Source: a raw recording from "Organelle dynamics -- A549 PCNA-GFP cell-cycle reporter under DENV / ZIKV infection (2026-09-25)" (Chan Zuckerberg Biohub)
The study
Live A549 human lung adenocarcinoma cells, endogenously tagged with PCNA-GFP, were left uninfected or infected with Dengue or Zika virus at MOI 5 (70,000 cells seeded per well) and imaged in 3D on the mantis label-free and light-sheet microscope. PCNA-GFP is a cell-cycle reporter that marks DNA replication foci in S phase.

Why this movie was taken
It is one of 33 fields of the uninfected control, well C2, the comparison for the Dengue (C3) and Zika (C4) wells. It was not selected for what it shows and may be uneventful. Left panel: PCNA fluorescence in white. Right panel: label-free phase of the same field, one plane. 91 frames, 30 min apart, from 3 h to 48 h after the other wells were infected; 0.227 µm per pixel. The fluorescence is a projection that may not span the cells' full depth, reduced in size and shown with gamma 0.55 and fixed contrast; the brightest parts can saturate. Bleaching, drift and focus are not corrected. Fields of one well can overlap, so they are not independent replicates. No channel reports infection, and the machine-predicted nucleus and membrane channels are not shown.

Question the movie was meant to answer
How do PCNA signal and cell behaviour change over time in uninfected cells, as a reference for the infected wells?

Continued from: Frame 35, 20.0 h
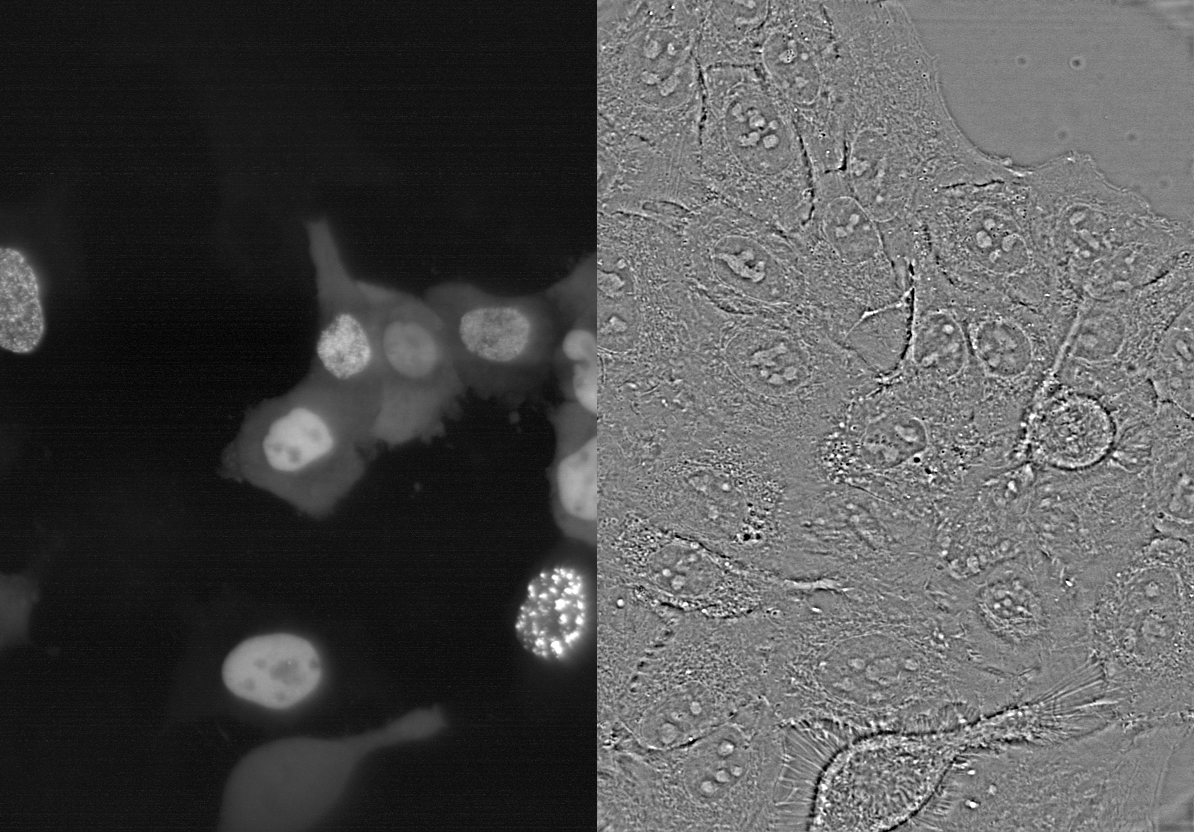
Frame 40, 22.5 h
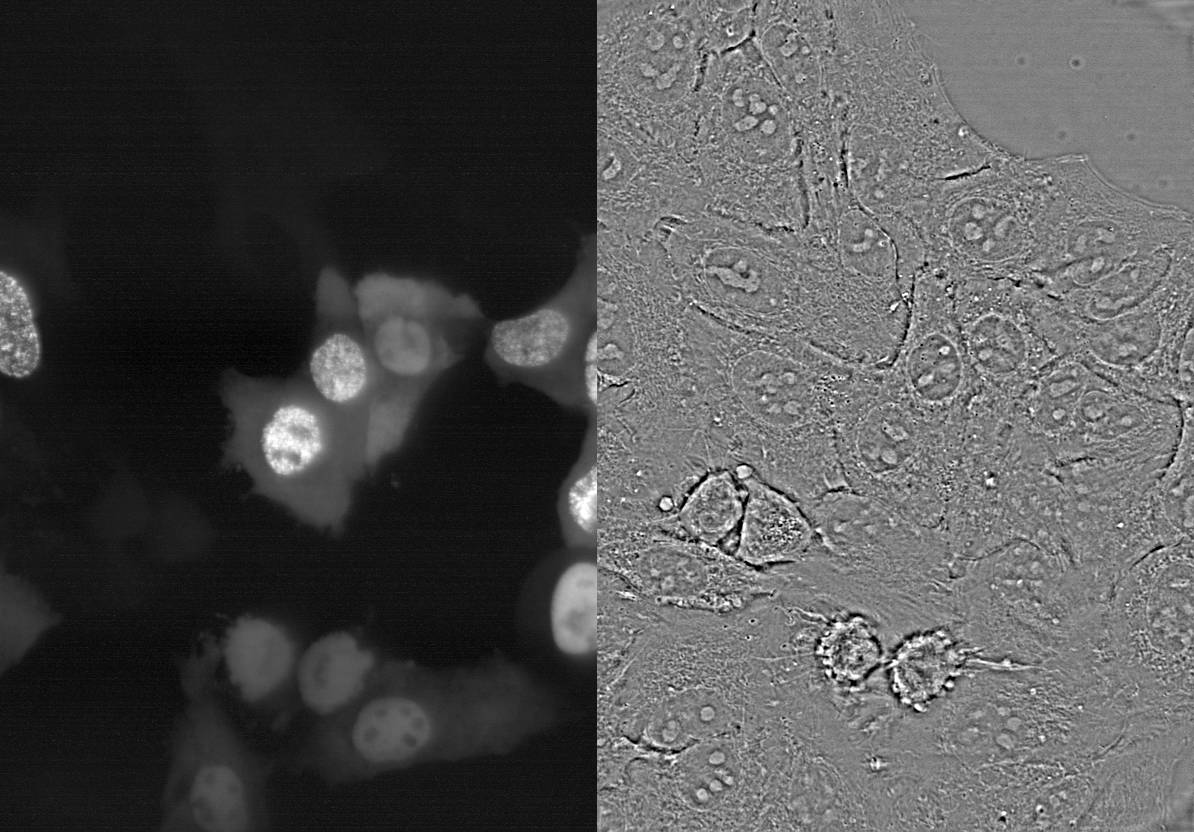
The daughters of earlier divisions are starting S phase while older cells finish their cycles. The lower-left central daughter lights up with PCNA foci at 21 h, confirming that its enlarging, PCNA-rich nucleus was in late G1, a phase lasting about 10 h. The right-edge daughters form foci by about 20.5 and 21.5 h, after a G1 of 7.5 to 8.5 h. The remaining central daughter stays smooth.

The right lower sister unloads its last clamps by 21 h, about an hour behind its sister, and remains in G2. The left sister has already divided: PCNA fills an elongated, not yet round cell at 22 h, and two blebbing daughters lie apart at 22.5 h, about 2.5 h after S ended. The lowest cell divided by 20.5 h; its daughters flatten and gradually re-import PCNA.

Two more PCNA-dim cells divide. One is the cell at left centre that carried swollen vesicles: they shrink by 20.5 h, the nucleus loses its outline at 21.5 h, and it is round at 22 h with two daughters at 22.5 h. Vacuolation was thus reversible and did not block mitosis. This cell shows faint PCNA when round, so low expression, not cell-cycle exit, explains its dimness. The notched nucleus still replicates, its foci coarsening.

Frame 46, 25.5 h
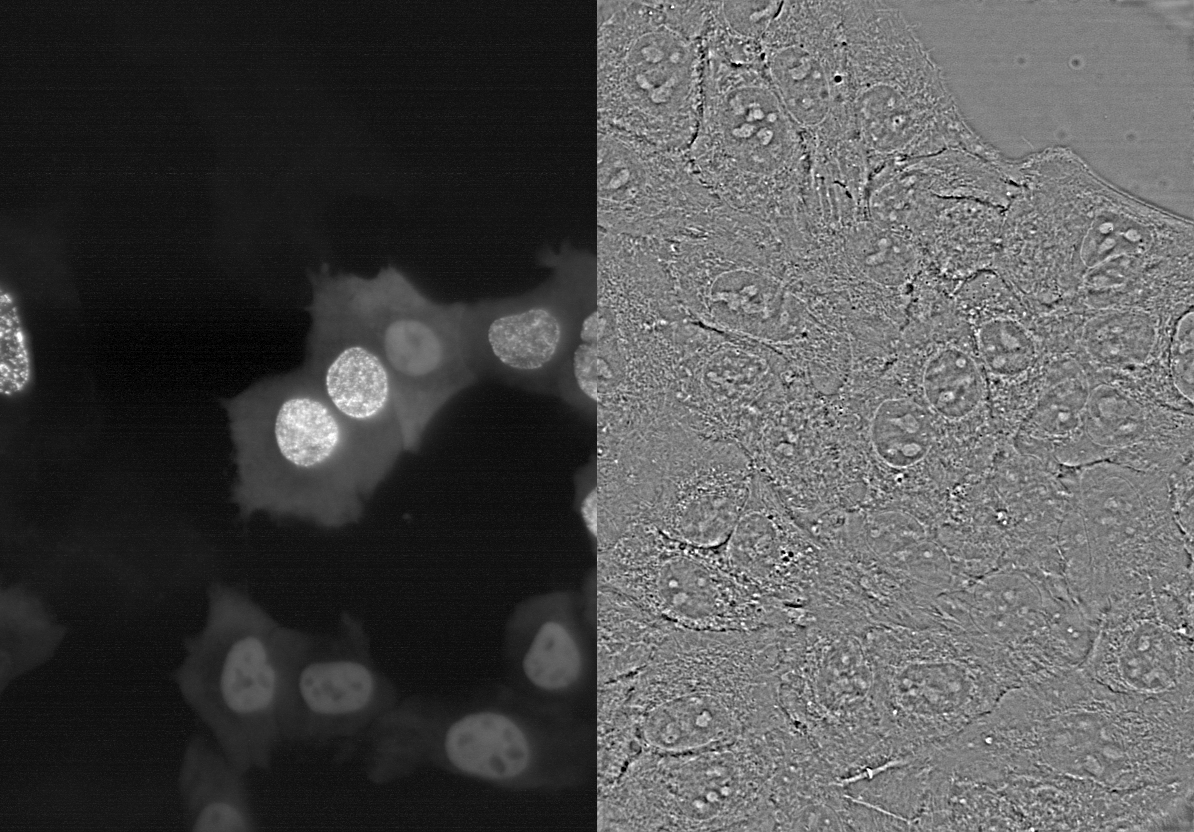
The right lower sister completes mitosis, about an hour behind its sibling. PCNA fills its swollen, rounded body by 23 h, after envelope breakdown. Two daughters are present by 23.5 h, and the one in view concentrates PCNA in a new nucleus by 24 h. S exit to division again took about 2.5 h, so the lag built up during replication passed through G2 almost unchanged.

The left sister's daughters spread quickly, with new nuclei visible by 23 to 23.5 h and nucleoli soon after, consistent with early G1. The notched nucleus now holds large, separate PCNA clusters, the late-S stage, about 13 h after its first foci, which makes replication far likelier than repair. Three central daughters keep replicating; the fourth remains smooth about 16 h after birth, so its G1 is long.

PCNA-dim cells keep dividing; one rounds at the free edge and reveals faint PCNA at 23.5 h. Another passes from grainy, condensing chromatin at 24 h to a teardrop with a chromosome plate at 24.5 h, and two new nuclei lie in its place by 25.5 h. A third shows a plate while still polygonal at 25 h. Full rounding is therefore not required for chromosomes to align here.

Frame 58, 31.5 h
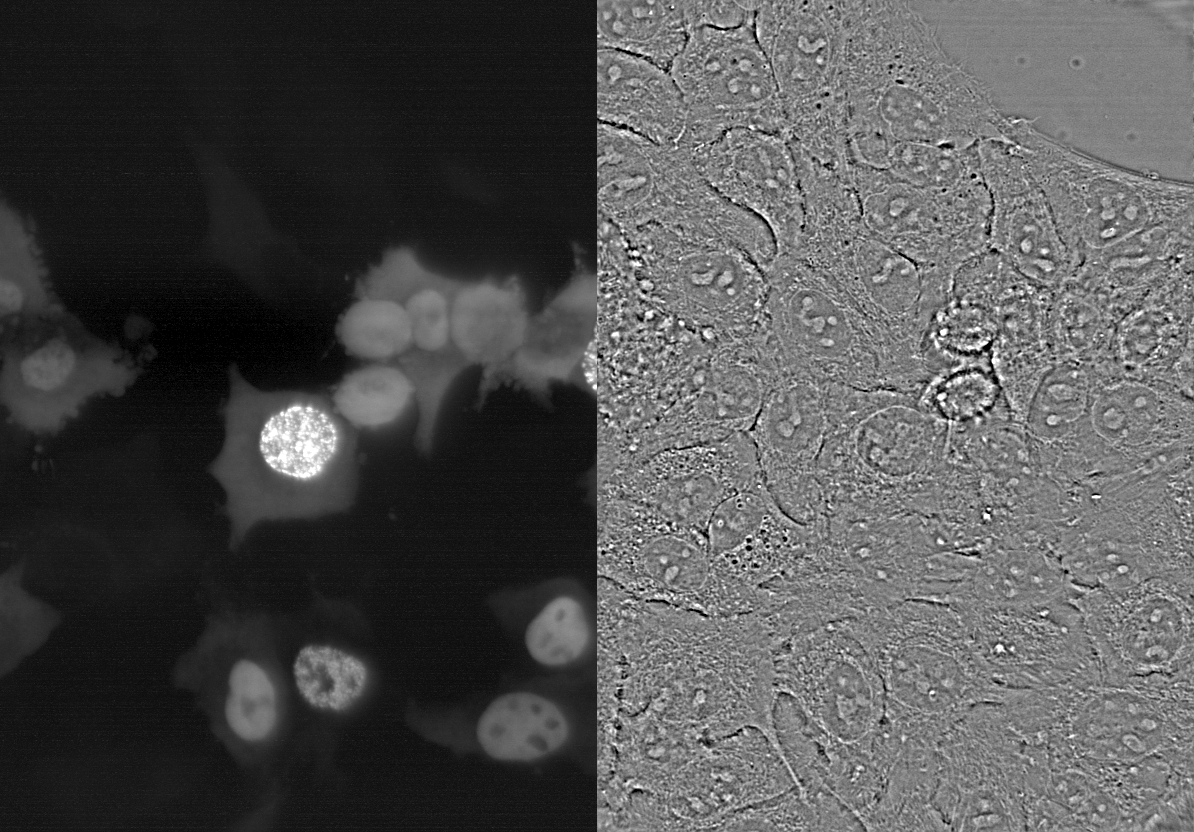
Two central cells complete the first birth-to-division cycles captured here. The daughter nearest the right edge reaches late S by 27.5 h, unloads PCNA by 28 h, is round with PCNA throughout and a dark plate-like band at 29.5 h, and has two daughters by 30 h that bleb at 30.5 h. The upper-left cell follows: its late clusters are gone by about 29 h, PCNA fills it at 31 h, and two compact, PCNA-filled daughters lie together by 31.5 h. Both spent roughly 11 to 12 h in S and took 2 to 2.5 h from S exit to division. The lower-left cell still replicates, its foci coarsening after 10.5 h. The fourth remains smooth more than 22 h after birth, so prolonged G1 or quiescence is possible.

The notched cell loses its last foci by 27.5 h, is round with a plate-like band at 31 h and has divided by 31.5 h, which settles its earlier foci as replication. Its daughters bleb while small nuclei already concentrate PCNA.

Below, one of the left sister's two adjacent daughters forms foci by 30 h, after a G1 of about 7.5 h; its sibling stays smooth.

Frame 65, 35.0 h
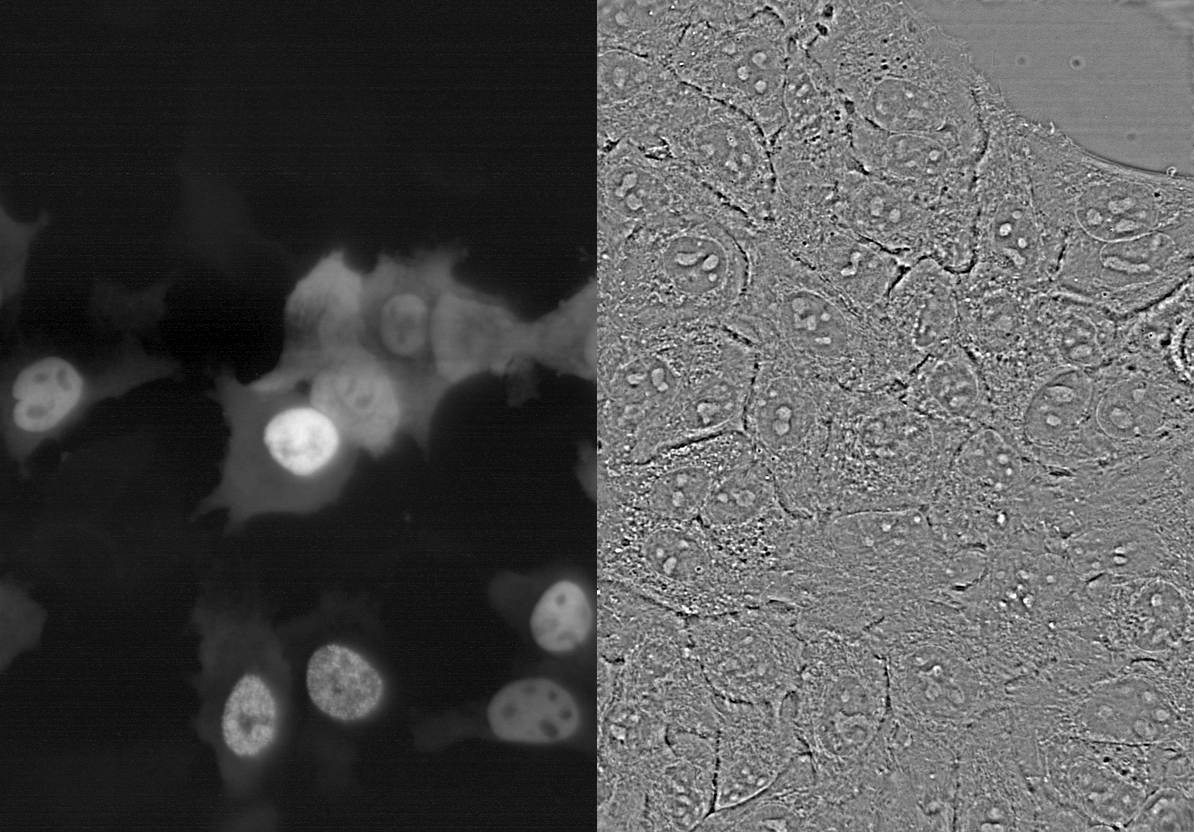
The lower-left central cell finishes replicating and enters G2. Its PCNA stands in large, bright late-S clusters at 33 h, a few spots at 33.5 h, and is smooth around dark nucleoli by 34 h, as clamps unload after the last heterochromatin is copied. Its S phase lasted about 13 h, close to the earlier central cells, so its delayed cycle mainly reflects a longer G1.

Below, the left sister's second daughter forms foci by 33 h, about 3 h after its sibling. S entry has therefore diverged between them, unlike their near-synchronous parents' generation.

The newborn cells rebuild nuclear PCNA unevenly. The notched cell's daughter in view concentrates it strongly. The upper-left central cell's two daughters are parting: the lower one shows a growing nuclear signal around its nucleoli by 34.5 to 35 h, whereas the upper one flattens with a nucleus dimmer than its cytoplasm, perhaps reflecting slower import or a different PCNA balance. The fourth central daughter still lacks foci.

PCNA-dim cells at lower left retract around 32 h, and one is round with a plate-like band at 32.5 h before the group respreads, so divisions are probable. A cell at the right edge is rounding at 35 h, possibly for mitosis.

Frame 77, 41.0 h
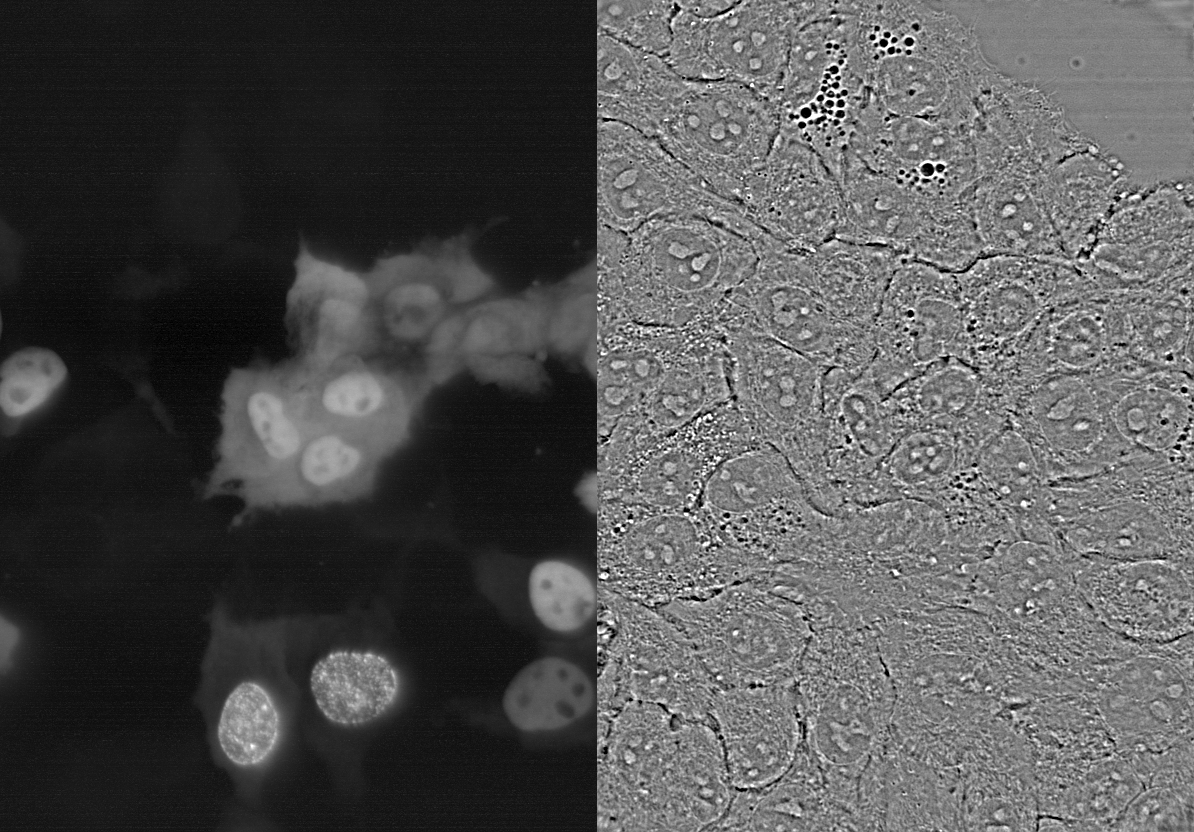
The lower-left central cell completes its cycle, about 25 h after its birth. By 35.5 h it is round with PCNA throughout after envelope breakdown, and two daughters are present at 36 h, their nuclei visible from 36.5 h; these concentrate PCNA steadily through 41 h as import rebuilds the nuclear pool. S exit to division again took about 2 h. Beside them the lower daughter of the upper-left cell fills its nucleus with PCNA, from about 1.4 times the cytoplasm at 36 h to twice it at 41 h, while its sister still shows little enrichment: recovery differs even within one division.

Below, both replicating siblings stay in S, with stronger rims and coarser foci by 41 h suggesting mid S. The notched cell's daughter remains smooth about 10 h after birth. Two other nuclei beside the replicating pair, daughters of the lowest cell and right sister, have stayed smooth for about 20 and 17 h, suggesting prolonged G1 or quiescence.

Near the free edge, small dark vesicles in PCNA-dim cells multiply from 35 to 36 h, then enlarge and persist. Since dense nucleoli look bright here, these are probably fluid-filled vacuoles, such as swollen endosomes or macropinosomes, although lipid droplets remain possible. Crowding, nutrient or light stress could contribute; vacuolation alone therefore cannot indicate infection.

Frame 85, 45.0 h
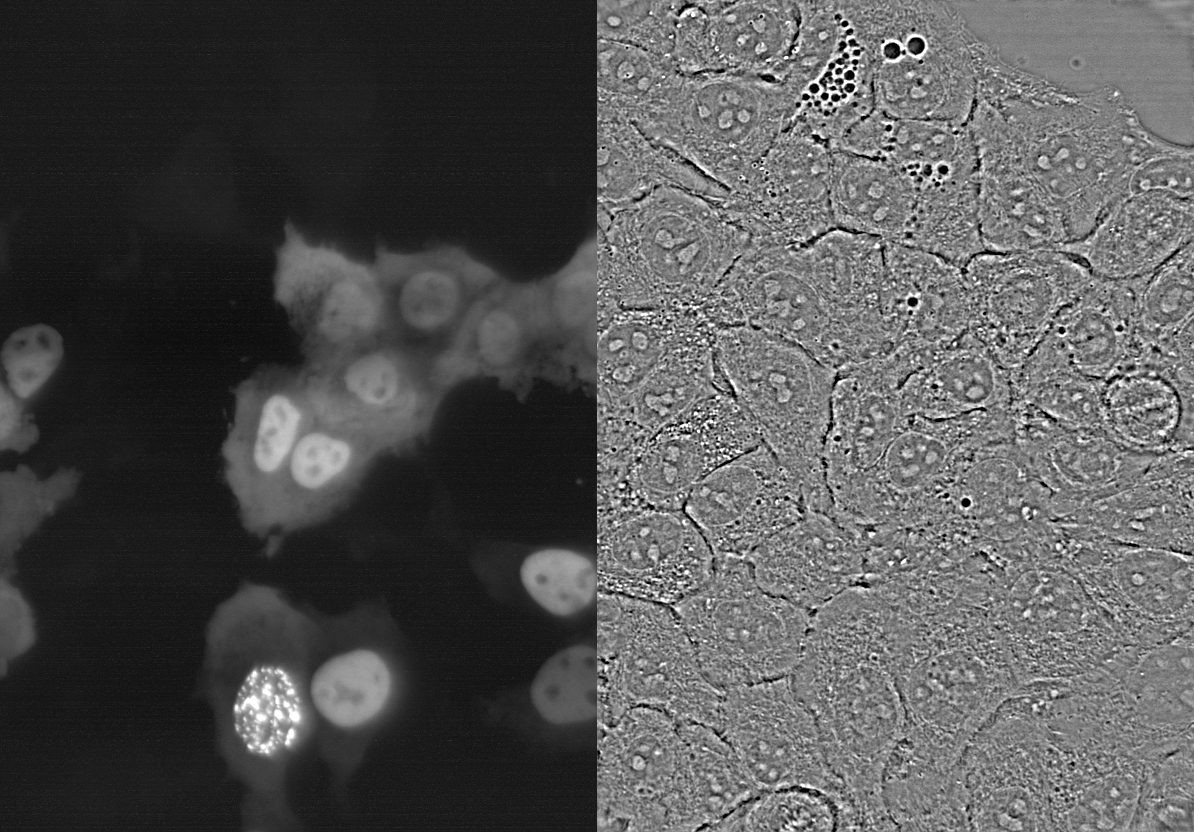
The two lower siblings move through late S phase one after the other. The right nucleus gathers PCNA from fine foci into large clusters by 42.5 to 43 h, keeps only a few spots at 43.5 h and is smooth by 44 h, as clamps unload and it enters G2. The left nucleus reaches the large-cluster stage by 44.5 to 45 h, about 2 h later. The first to start S is also the first to finish; its S phase lasted about 13.5 to 14 h.

The upper-left central cell's late-recovering daughter finally shows clearer nuclear PCNA by 44.5 to 45 h, about 13 h after division and many hours behind its sister. That sister, the upper of the three brighter central nuclei, now loses nearly half its nuclear signal while its two neighbours do not dim, so bleaching alone is unlikely; lower PCNA or a change in nuclear depth could explain it.

The fourth central daughter and the two smooth nuclei beside the replicating pair still form no foci.

Near the free edge, several vacuoles give way to two large ones, suggesting fusion. A PCNA-dim cell near the right edge is round with a central band at 45 h, probably a metaphase plate.

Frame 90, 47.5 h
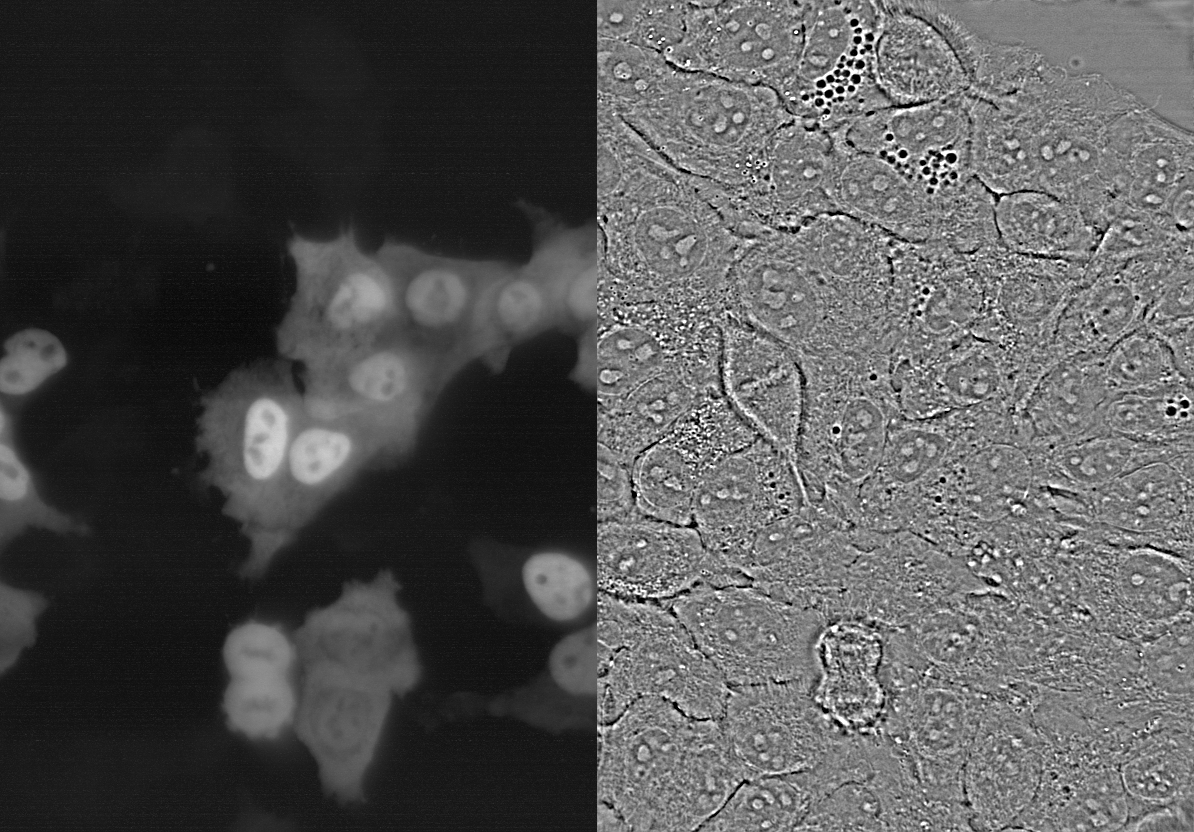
Both young lower cells complete their cycles. The right cell's nucleolar shadows fade at 45.5 h, probably in prophase. By 46 h it is round and filled with PCNA except for a dark band, probably the metaphase plate, and two daughters are present at 46.5 h. The left cell unloads nearly all its late-S clamps between 45 and 45.5 h. PCNA floods its still elongated body by 47 h, and at 47.5 h it is cleaving, with a dark bar in each half where segregated chromosomes exclude the clamp. S exit to division took about 2 to 2.5 h in each, and they divided only about 1 h apart. Their 3 h lag at S entry therefore narrowed mainly during S, which lasted about 12.5 h in the later cell against nearly 14 h in the earlier one.

PCNA-dim cells also keep dividing in the now crowded sheet. One at left centre carries a plate-like band while still spindle-shaped, so full rounding need not precede chromosome alignment. The bright central pair remains smooth about 11 h after birth, consistent with G1. The fourth central daughter is still smooth after 38 h, and two nuclei near the dividing pair after 24 to 27 h, so these have probably left the cycle at least temporarily.

